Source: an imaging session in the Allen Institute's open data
# A motor cortex neuron that kept time with noradrenaline axons, and then went quiet

In this session a mouse could earn water by activating one neuron in its motor cortex. Running through the same patch of tissue were axons from the locus coeruleus, the small brainstem nucleus that supplies the cortex with noradrenaline. Of 148 neurons measured, none followed those axons more closely than the one that controlled the water.

That neuron never showed signs of learning. It burst freely for ten minutes, then fell almost silent while fifteen other cells quietened, and the rewards all but stopped. It had made the reverse switch before the task began, as the apparatus was being readied. The session suggests how closely a single cortical cell can be tied to the animal's general state or movements, and shows what the noradrenaline input does as that cell switches off.

## The system and the experiment

Other work has established that noradrenaline axons in the cortex track arousal. Their bursts accompany quick dilations of the pupil (Reimer et al., 2016), and axons millimetres apart share a signal tied to whisking and walking (Collins et al., 2023). They also report mismatches between movement and its visual consequences, and stimulating them speeds cortical plasticity (Jordan and Keller, 2023). They could therefore serve both to keep a circuit active and to tell it when to learn.

The mouse was a four-month-old female, head-fixed in a tube. Her cortical neurons carried a red calcium indicator, jRGECO1a, and her noradrenaline axons a green one, jGCaMP8s. A two-photon microscope recorded both colours about 19 times a second across 0.56 mm of primary motor cortex. The depth was not recorded, though this task normally targets layer 2/3. The axons' signal is an estimate of their pooled calcium, weighted towards the brightest fibres, and does not measure noradrenaline release itself.

Each trial began with a water spout being sent to its starting position out of reach, followed 0.18 s later by a tone. Activity in one chosen cell, the conditioned neuron, then drove the spout towards the mouth. If it arrived within 10 s, a lick released water. Mice typically learn to raise the chosen cell's activity within tens of trials (Daie et al., 2026, preprint). This mouse ran 85 complete trials in 17 minutes. No pupil or body measurements were available, so "working" (the first 55 trials) and "idle" (the long runs of misses afterwards) describe her performance, which by design depended on that one cell. They are not direct readings of alertness or effort.

## The axons act together, and some neurons go with them

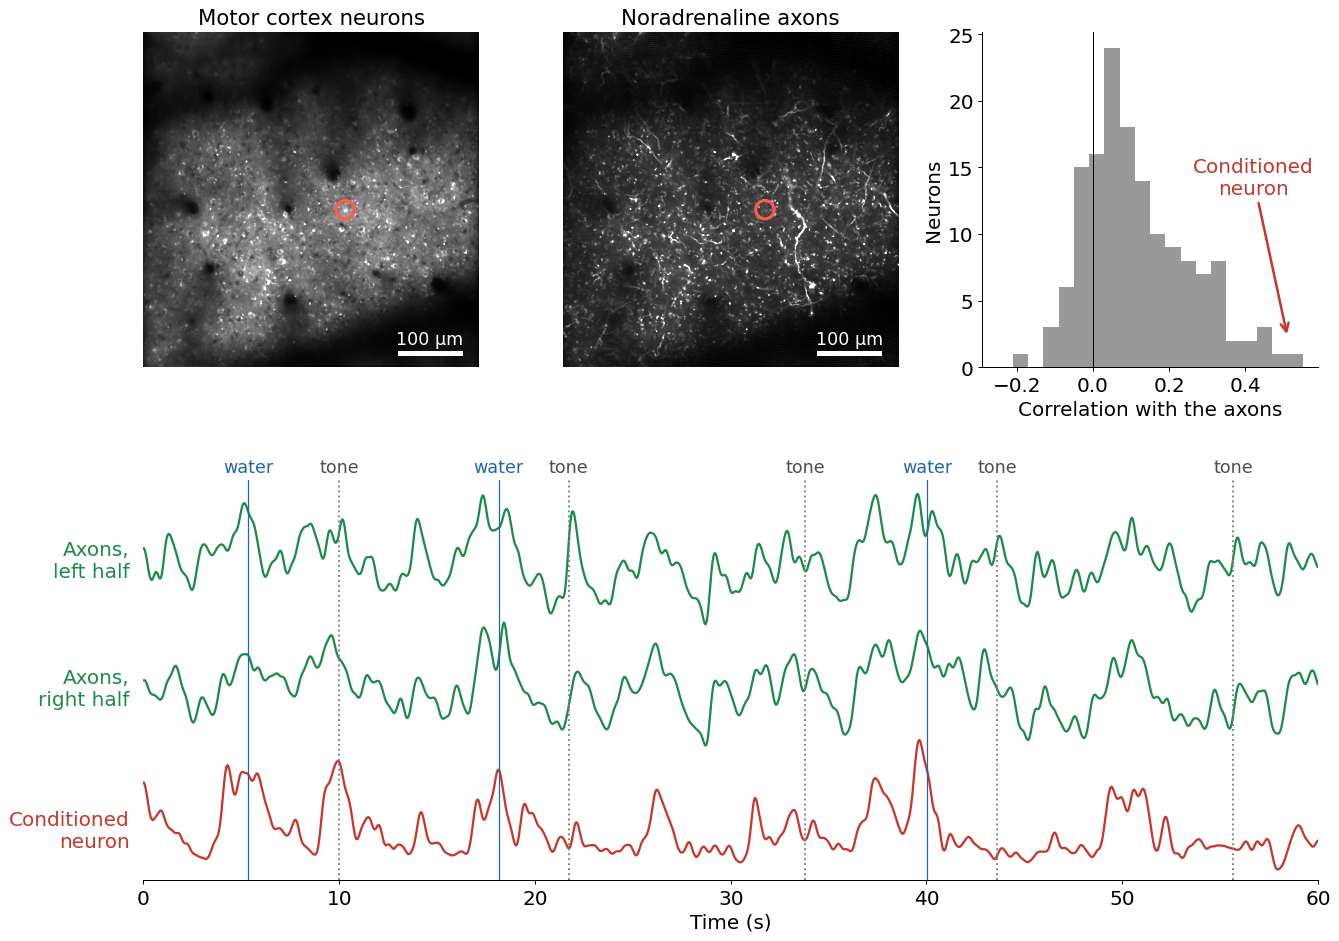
The two pictures show the same field in each colour, with the conditioned neuron circled. The traces show one minute of the task, each scaled to its own range of fluctuation.

The noradrenaline axons behaved largely as one input. Those in the left and right halves of the field rose and fell together with a correlation of 0.78. Of 50 stretches of axon, 41 significantly followed the opposite half and hardly any opposed it, although several stretches may be branches of the same cell. The signal was restless, swelling and sinking every few seconds. Tones, licks and water accounted for only 18% of its variance.

The cortical neurons shared in it unevenly. Of the 148, 81 rose with the axons more than time-shifted comparisons allow, and 7 moved against them. The counts were 63 and 13 under a stricter allowance for light from the neuropil, the mesh of fibres around each cell. Most links were weak, with a median correlation of 0.09. Their strength was nonetheless stable: the cells' values in the first half of the session predicted those in the second with a correlation of 0.84. Lying close to a labelled axon made no detectable difference.

The conditioned neuron stood at the top, at 0.51, with one other cell practically level. Cells are normally picked for this task because they are very active, and its unusually clean signal helped, but it still ranked fourth once noise was allowed for. The correlation remained 0.43 after accounting for task events and image motion, and 0.27 after also removing the activity of the surrounding tissue. The moving spout did not create the link, which was 0.50 in the intervals when the cell had no control over it. Optical crosstalk cannot explain it either. Red light leaking into the green channel contributed about 1% of the axons' fluctuations, and apparently inert fluorescent specks among the axons correlated with the neuron at only 0.10.

Neither signal led the other by more than about 50 ms, though the two indicators differ in speed. Noradrenaline acts through relatively slow receptors, so it probably did not trigger each burst. More likely, the locus coeruleus and this group of cortical cells received a common drive linked to brief movements or surges of arousal.

## The conditioned neuron did not improve, and then it switched off

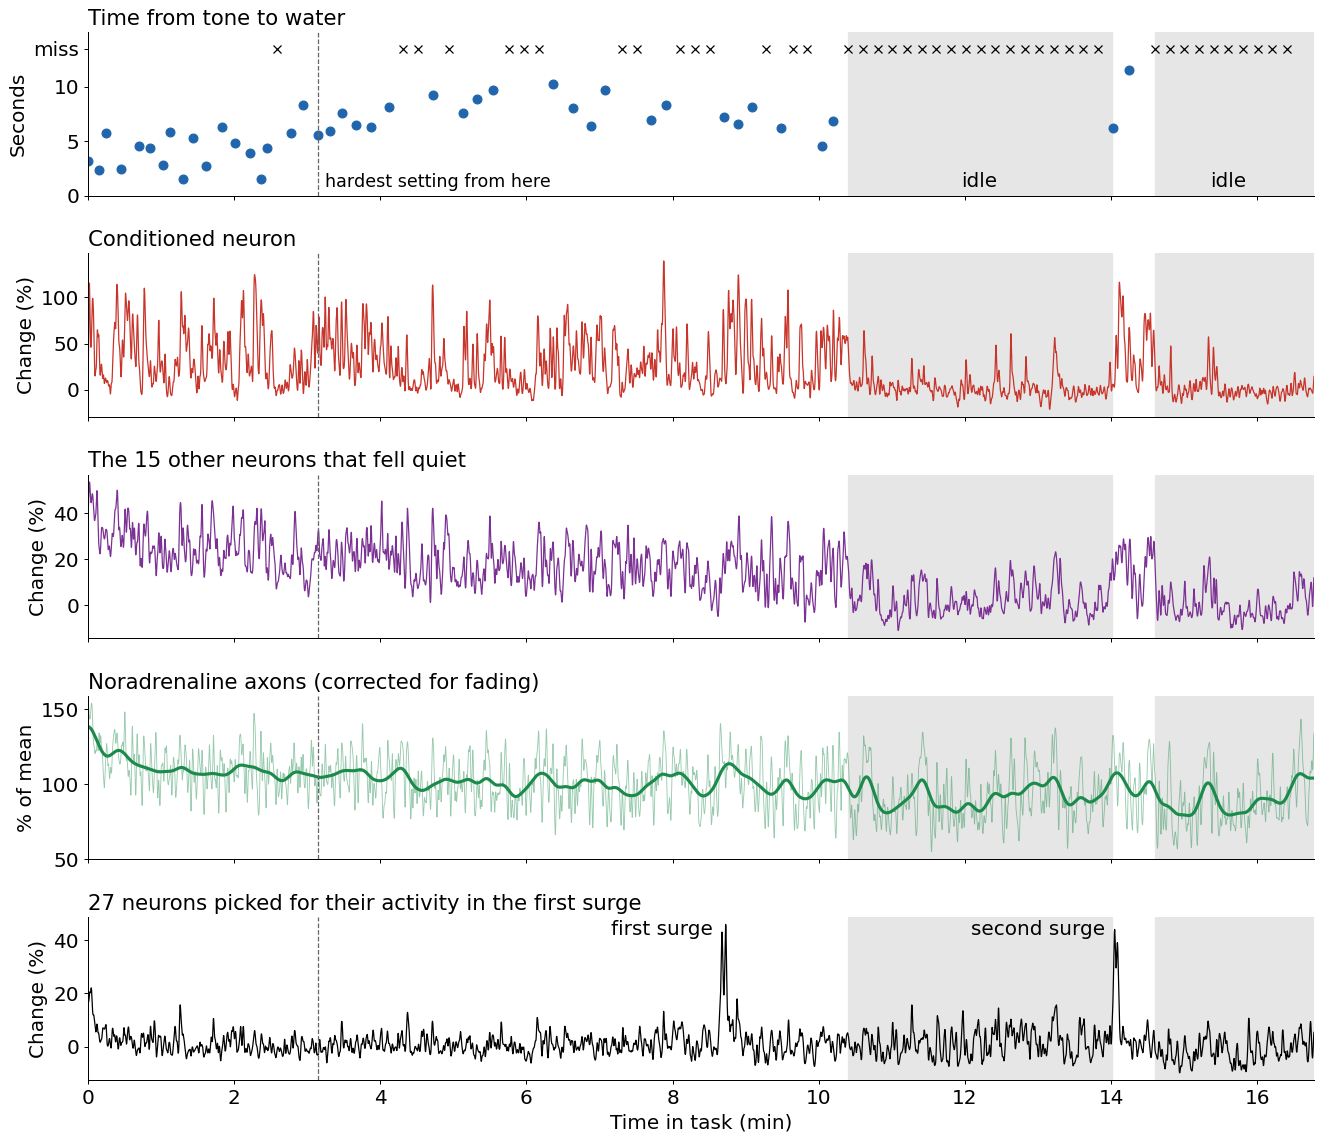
The task was made harder twice, at about trials 14 and 20, until the spout needed roughly three times as much activity to arrive. The conditioned neuron did not compensate. Rewards fell from 18 of the first 19 trials to 22 of the next 36, and the median wait grew from 4.4 to 7.4 s. The cell's mean activity showed no upward trend across those 55 trials. Its timing was also wrong for the job: in 25 of the 36 hard trials it was less active one to three seconds after the tone than just before it. The experimenter's own note records no obvious learning.

At 10.4 minutes the cell stopped. It had been strongly active, meaning at least 1.5 times as bright as needed to move the spout, for 22% of the time during the hard trials. In the idle periods, shaded grey in the figure, that share was 2%. Only 2 of the last 30 trials were rewarded. Even at the easiest setting, this activity would have earned only about 8.

The cortex as a whole did not shut down. Three quarters of the neurons, 111 of 148, changed their mean brightness by less than 5%. Sixteen, including the conditioned neuron, lost more than 10%, though most of them went on fluctuating, and two gained as much. The more closely a cell had followed the axons while the mouse worked, the more it lost afterwards (rank correlation 0.52). Meanwhile slow fluctuations in the neuropil grew by about a quarter, as expected if the animal was settling into quiet wakefulness.

Fading of the indicator does not explain the silence. Allowing for dimming raises the conditioned neuron's idle activity only from 2% to 4% of the time. More tellingly, the loss was reversible. For half a minute around the two late rewards, the neuron was strongly active 44% of the time, and 15 of the 16 cells brightened again, on average recovering all they had lost.

The axons declined more gently. Assuming that they faded at the same rate as the specks, their signal stood at 111% of its session mean in the early trials, 101% in the hard trials and 90% when the mouse was idle. It was back at 101% during the brief return. But it reached similar levels at other idle moments without any reward following. Nor did its level before a hard trial reliably distinguish hits from misses, whereas the conditioned neuron's own activity did, ranking a hit above a miss in 79% of comparisons.

One plausible mechanism is a threshold: a gradual loss of excitatory drive leaves most cells unchanged but quietens those that depend on it. In deeper layers of motor cortex, noradrenaline does supply extra drive to a subset of neurons during movement (Schiemann et al., 2015). Whether it did so here is unknown. The mouse may simply have stopped making some movement that these sixteen cells accompany.

## The same switch existed before the task

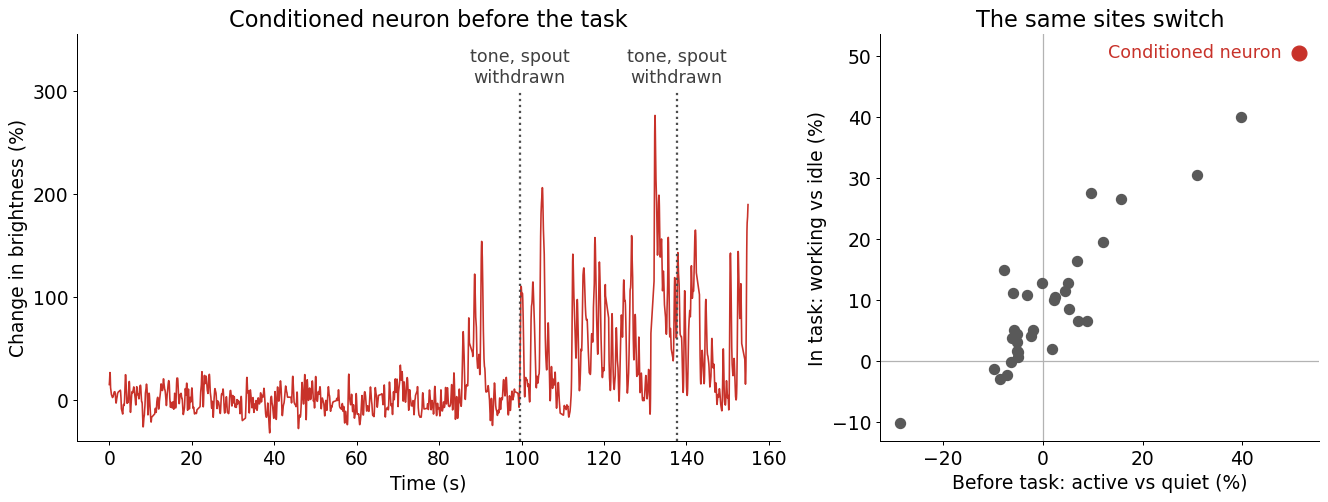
About ten minutes before the first trial, the field was recorded for 155 s. This was meant as rest, but the task was twice started and abandoned during it, each time with a tone and a withdrawal of the spout. The conditioned neuron showed no strong activity for the first 86 s. It then burst for about six seconds, paused, and resumed with the first tone, at 100 s. From 86 s onwards it was strongly active for 38% of the time. Allowing for the brighter image at that stage, the share was 25 to 30%, close to what it managed in the hard trials.

Other cells changed with it. For 32 further cells and small patches of tissue followed in both recordings, the change from the quiet to the active part of this period predicted the difference between idling and working in the task, with a rank correlation of 0.73. The first six seconds of bursting, before either tone, already showed the pattern (0.58). The sites that brightened most were largely those that later dimmed most when the rewards stopped. One site did the opposite on both occasions. The pattern of which sites fluctuated together was also similar before and during the task (correlation 0.68).

The working pattern was therefore not created by that day's training. The circuit already had an active and a quiet mode, and the task paid out when it was in the active one. This rests on a single transition, which the experimenter's preparations may well have provoked, and the axons could not be measured during it.

## The axons kept answering after the rewards had stopped

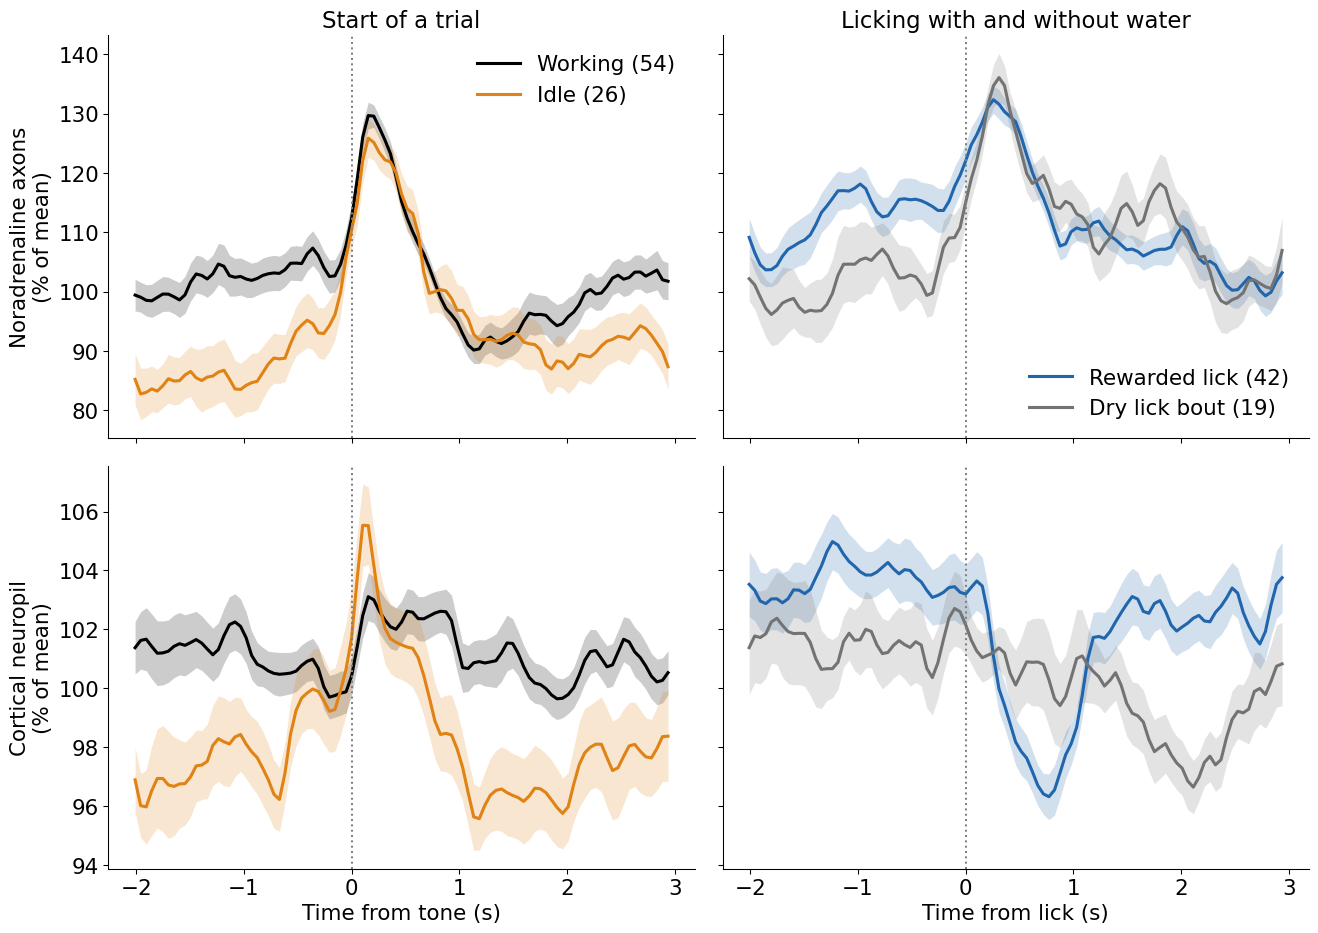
The left panels show the start of a trial, with standard errors shaded and trial counts in brackets. The axons gave a sharp burst that began around the spout's reset, peaked about 0.1 s after the tone and was gone by 0.8 s. Spout and tone always came together, so their contributions cannot be separated.

If this burst depended on recent success, it should have vanished during the long runs of misses. It did not. The axons rose on 47 of 54 working trials and on 25 of 26 idle trials. While the mouse worked, they climbed from 104% of their mean brightness to an average of 127% around the peak. While she idled, they climbed from 89% to 122%. The background had fallen but the peak was nearly the same, so the step was larger. The inert specks changed by no more than 4 percentage points.

The cortex also took a larger step at the start of a trial when the mouse was idle. The neuropil rose by 5.9 points, against 1.6 during work, again largely because it started lower. Depending on the interval measured, 12 to 19 neurons responded significantly in the idle trials, compared with one or two in equally small samples of working trials. The responders tended to be cells that followed the axons. This heightened response did not last: the neuropil's rise shrank from 8.3 points in the first 14 idle trials to 3.1 in the last 12, and the axons' peak slipped from 127% to 116%.

The signal to begin was thus still reaching both the locus coeruleus and motor cortex long after the rewards had ceased. What had gone was the sustained activity between tones. The burst looks like an alerting response to a sudden event, and it was not enough to restart the conditioned neuron for long. It could also carry some hope of water, since the mouse still licked on one idle trial when the spout came near.

## The axons burst with licking, with or without water

The right panels compare licks that released water with bouts of licking that began too early and found the spout dry. The axons peaked about 0.3 s after either. Around the peak they averaged 130% of their mean after the 42 rewarded licks and 132% after the 19 dry bouts. They also burst when the mouse resumed licking well after a reward. When a trial ran out of time, they did nothing detectable.

Much of what looks like a reward signal here can therefore be explained by starting to lick, or by touching the spout. Water seems to add a smaller part. On the 26 trials in which the mouse had already begun licking, its arrival still added about 10 points (p = 0.03), roughly half as much as the start of a bout. The burst did not grow with the length of the wait.

This matters for learning. The burst did not single out the lick that delivered water. Yet the dry bouts were seldom failures: they came when the spout was nearly in place, and about four in five were followed by water within a few seconds. The burst could therefore still mark approaching success. Because these axons were pooled, a minority of reward-selective fibres could also have been missed.

## Water briefly hushed the cortex

The cortex did distinguish the two kinds of lick. About a quarter of a second after water, the neuropil dimmed abruptly. It reached its low point at 0.8 s and had largely recovered by 1.2 s. The dip averaged 6.4 percentage points and appeared after 38 of the 42 rewards. About a third of it was a return from the raised activity that preceded a reward. Over the same interval, dry bouts produced only 1.1 points. The later sag in the dry trace falls when water arrived on most of those trials.

The image shifted sideways by less than 1 µm, mostly after the low point, and the inert specks changed by only about 2 points, close to their noise. Cell bodies were more divided than the neuropil. Fourteen were significantly suppressed and six excited, or ten and nine under the stricter allowance for neuropil light. The hush may therefore lie mainly in dendrites and incoming fibres. Individual cells kept their responses to water moderately well between early and late rewards (correlation 0.54), better than their weak responses to the tone (0.29).

The depth of the dip was not detectably related to the size of the axons' burst on that trial, which argues against noradrenaline as its cause. Inhibitory neurons in motor cortex are known to respond to reward (Lee et al., 2022) and could produce it. So could a pause in body movement while the mouse drinks. She licked about seven times a second for water and three times a second in dry bouts, so water and sustained licking cannot be told apart.

## A rare surge twice preceded a return of rewards

The bottom trace of the session figure shows something unexpected. At 8.7 and 14.1 minutes, a different set of neurons flared for four to five seconds, each time with two peaks, while the neuropil brightened by about 16%. Of 27 cells strongly recruited in the first surge, 19 were recruited again in the second. Across all neurons the two patterns correlated at 0.73, and no other moment in the session resembled the first surge by more than 0.25. Only two of the 27 belonged to the group that fell quiet in the idle periods.

Both surges came at the end of a run of failures. The first came after three misses and was followed by three rewards. The second came after eighteen misses and was followed by the last two rewards of the day. Each time the axons rose as the surge began, and the conditioned neuron took up sustained bursting as it ended.

A reasonable guess is that the surge is the cortical side of a rare, stereotyped act, such as a stretch or a change of posture, that came with renewed arousal. Two events found after the fact cannot establish this, and seven other spells of one to three misses ended without one.

## What this session suggests

In this one mouse, on one day, the cell that controlled the water belonged to a small group of motor cortex neurons with an active and a quiet mode. The active mode existed before the task, waxed and waned with the noradrenaline axons, and could be lost while the response to each new trial remained. Nothing was manipulated, so the axons may be a marker of that mode without being its cause.

It is tempting to connect this with the failure to learn. A neuron bound to general state or movement can earn water whenever the animal is lively, which may leave little pressure to control it selectively until the task becomes hard. That is a guess, and fatigue or waning thirst could equally have ended the effort. It does make a testable prediction: conditioned neurons that follow the noradrenaline axons closely should give easy early success and poorer learning than neurons that do not.

